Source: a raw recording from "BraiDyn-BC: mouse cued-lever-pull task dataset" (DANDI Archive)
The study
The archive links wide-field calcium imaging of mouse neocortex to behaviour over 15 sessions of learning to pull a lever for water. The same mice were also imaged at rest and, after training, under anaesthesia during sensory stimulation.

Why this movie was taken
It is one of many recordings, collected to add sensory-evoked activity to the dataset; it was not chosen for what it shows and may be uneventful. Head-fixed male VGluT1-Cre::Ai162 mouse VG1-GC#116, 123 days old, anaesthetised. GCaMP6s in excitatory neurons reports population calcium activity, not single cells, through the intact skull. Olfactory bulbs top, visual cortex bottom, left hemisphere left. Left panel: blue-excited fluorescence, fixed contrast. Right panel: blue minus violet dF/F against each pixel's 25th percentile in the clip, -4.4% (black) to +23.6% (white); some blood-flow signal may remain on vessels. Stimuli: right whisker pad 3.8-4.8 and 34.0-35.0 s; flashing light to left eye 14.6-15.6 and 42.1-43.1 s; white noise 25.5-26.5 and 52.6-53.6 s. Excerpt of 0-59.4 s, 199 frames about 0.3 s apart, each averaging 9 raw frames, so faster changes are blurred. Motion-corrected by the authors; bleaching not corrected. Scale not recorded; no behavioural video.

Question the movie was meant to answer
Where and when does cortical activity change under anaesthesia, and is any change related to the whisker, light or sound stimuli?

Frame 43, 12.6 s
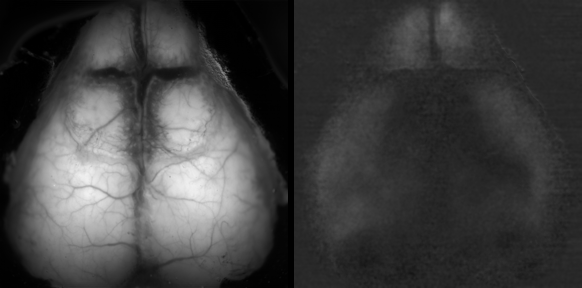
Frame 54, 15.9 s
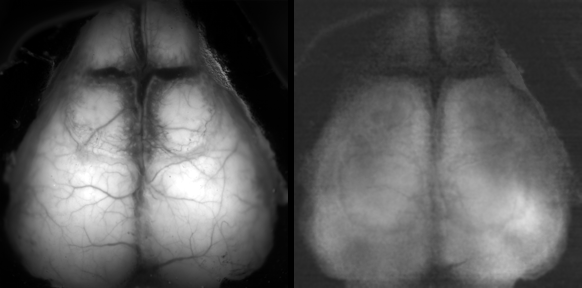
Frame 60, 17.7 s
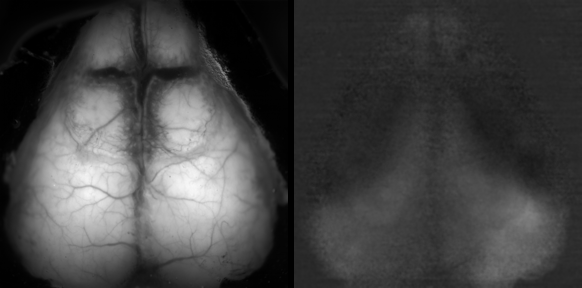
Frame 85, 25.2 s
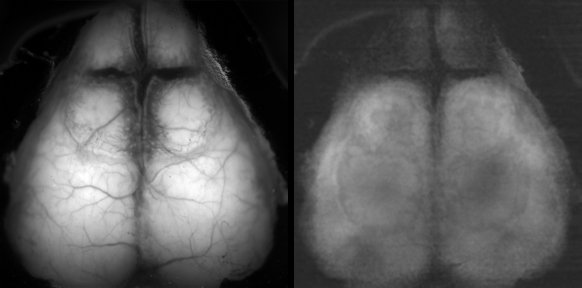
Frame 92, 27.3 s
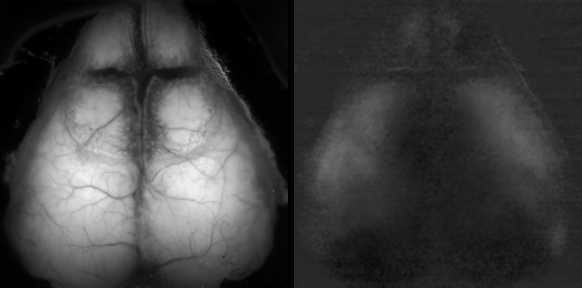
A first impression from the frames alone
The same visual patches either skip a cortical wave or fire last in it. The frames show a compact patch at matching sites in both hemispheres. It stays dark while its surroundings are active at 13.5, 30.3 (weaker) and 54.3 s. It is among the last active sites at 35.4 and 40.5-40.8 s. The two sides can separate: at 38.4 s the left patch is dark while the right is active, and at 57.6 s the right is low. From the notes, the right patch rises while its neighbours fall at 39.3 s, so slow calcium clearance alone cannot explain late firing. Simple refractoriness also fits poorly, because the patches skip at 54.3 s after only weak recruitment at 51.3 s. Inference: these patches may be a semi-independent visual module, perhaps gated by its own thalamic drive, that joins the global slow wave only in some cycles. A borderline site that joins waves by chance is the simpler alternative.

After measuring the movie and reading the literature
Visual cortex joins anaesthesia waves to varying degrees
In one anaesthetised mouse, patches of primary visual cortex joined passing brain-wide slow waves by a graded, variable amount, sometimes weakly, late, early or alone; the misses were usually one-sided, and their cause was not tested.

First, what could not be tested or failed. No thalamic recording, violet-only movie or atlas registration was available. The claim that the two patches miss waves together failed: strong misses were both-sided in 3 of 56 matched waves across four anaesthetised clips, with 2.3 expected by chance, and one-sided in 13.

Under anaesthesia this mouse's cortex is swept by slow calcium waves. The first reader saw paired posterior patches either missed by a wave or firing last. The patches are real and visual: the right one lies on the left-eye flash response, assigned to VISp in the source paper. At 54.3 s both stay near baseline while their surrounds reach 3.3-3.5%; at 39.3 s the right patch rises while its surround falls. Uncorrected blue light shows the same differences.

The skip-or-last rule does not hold. Of 27 non-flash hemisphere-events, 5 have a ratio below 0.5 and 3 peak at least 0.6 s late, one of these probably a neighbouring wave; 9 peak early and 13 on time. Ratios fit one broad component here and in two other clips, two in the fourth. Skip and late are extremes of a mostly graded behaviour.

Left and right V1 residuals do correlate beyond shifted controls in 4 of 4 clips, but so do mirrored sites everywhere: V1 ranks at the 19th, 64th, 36th and 64th percentile of such pairs. Pairing is therefore general cortical symmetry. V1 is also not the only variable area; frontal and lateral sites score as high or higher here. Strong skips appear in 3 of 4 clips and 2 of 3 mice.

Wave strength predicts participation in the two other mice but not significantly in this one; preceding activity does in one. Cause and mechanism are untested, and local excitability fluctuation is a serious rival.

Could processing have made it? Averaging nine frames blurs lags below 0.3 s and may merge brief events, so small leads and lags are unreliable; it cannot by itself make a compact dark patch in a bright surround. Each pixel's 25th-percentile baseline in the excerpt sets zero, so "silent" means near that baseline. One minute out of 15 gives few events. Light scatter mixes patch with surround, and the posterior edge truncates the ring, which can inflate V1 residuals.

The source paper does not analyse these waves. The nearest work opened, in rats, reports locally asynchronous, hemispherically mirrored anaesthetic waves; variable visual timing is published in mouse. Only the V1-specific description is left as new.

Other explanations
1) Borderline site whose local excitability fluctuates, missing waves by chance on each side: about 25%. For: 13 of 16 waves with a strong miss were one-sided; both-sided misses 3 of 56 vs 2.3 expected (p 0.42); graded ratios. Against: graded L/R ratios correlate in 3 of 4 clips. It overlaps with the best explanation and the data do not separate them well; the paired-miss test has little power.
2) Discrete skip/join/late classes under a thalamic gate: about 6%. For: 54.3 and 39.3 s; two components in other2. Against: one component in 3 of 4 clips; early, on-time and lone events.
3) Refractoriness: ratio vs preceding patch level +0.17 main, +0.23 other6, -0.08 other3, all n.s.; -0.45, p 0.015 in other2, so possible there.
4) Wave strength: rho 0.02 main, 0.26 other6 (p 0.14), but 0.73 other2 (p<0.001), 0.39 other3 (p 0.029), pooled 0.32 (p<0.001). This meets the first reader's refutation condition in two mice, not in this one.
5) Wave direction: anterior lead null in all 8 hemisphere-clips (p 0.22-0.96), but more anterior participation went with less V1 in other2 R (-0.57, p 0.03) and main R (-0.55, p 0.05), uncorrected for 8 tests.
6) Blood flow or correction: below 3%; uncorrected blue shows the same residual (r 0.95-0.98). Main L violet residual correlates 0.45 with it, but at SD 0.49 against 1.94.
7) Stimulus after-effects: explain some right-side highs, not 38.7-40.8 s.

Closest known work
Nearest: PMC7835516 (opened by passages): wide-field calcium in isoflurane-anaesthetised rats; bursts are locally asynchronous, some waves only propagate locally, hemispheres mirror each other with high homotopic correlation, thalamic TTX shifts onset sites. Same: local departures from global waves and generic homotopic coupling. Differs: rat, burst suppression, no V1 participation count in the passages read. Left as new: only a V1-specific, wave-by-wave description in mouse under another anaesthetic.
PMC5401891 (opened by passages): voltage waves in barbiturate-anaesthetised mice fall into S-to-V, S-to-RS and V-to-M motifs. Same: visual cortex variably early or late. Differs: directional motifs, not an isolated V1 gap.
PMC8055070 (opened): an example where visual cortex leads, then lags with prolonged activation. Differs: not a participation statistic.
PMC11116703 (opened): separate visual ICA components in mouse wide-field under isoflurane. Differs: not wave by wave.
PMC6510533 (opened): awake mice; ongoing activity bilateral, less so in monocular V1, which resembles the low L/R rank in the main clip. Differs: awake.
PMC5328594 (opened): thalamic spikes linked to varied cortical motifs.
PMC9722264 (opened): slow-wave vs persistent state. PMC10011502: seen in search only.

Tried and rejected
Special bilateral V1 coupling: rejected after comparison with 223-254 mirrored pairs per clip, and it also fails with all stimulus periods removed (percentile 9, 63, 54, 65). Paired misses above chance: not found. V1 as uniquely decoupled: rejected. Two-class participation: not supported in 3 of 4 clips, supported in other2. Refractoriness, strength and direction: not significant predictors in this mouse, apart from a borderline anterior-participation effect on the right. Slow multi-wave V1 states: serial correlation inconsistent, -0.36 to +0.18. Awake comparison: V1 L/R residual r 0.34, percentile 12, in the same mouse during the task; patch placement carried over unregistered, so weak. Visible V1-only frames at or within 4 s of a flash in other2 and other3 were not counted. Edge sites with skip=1.0 were treated as dim rim.

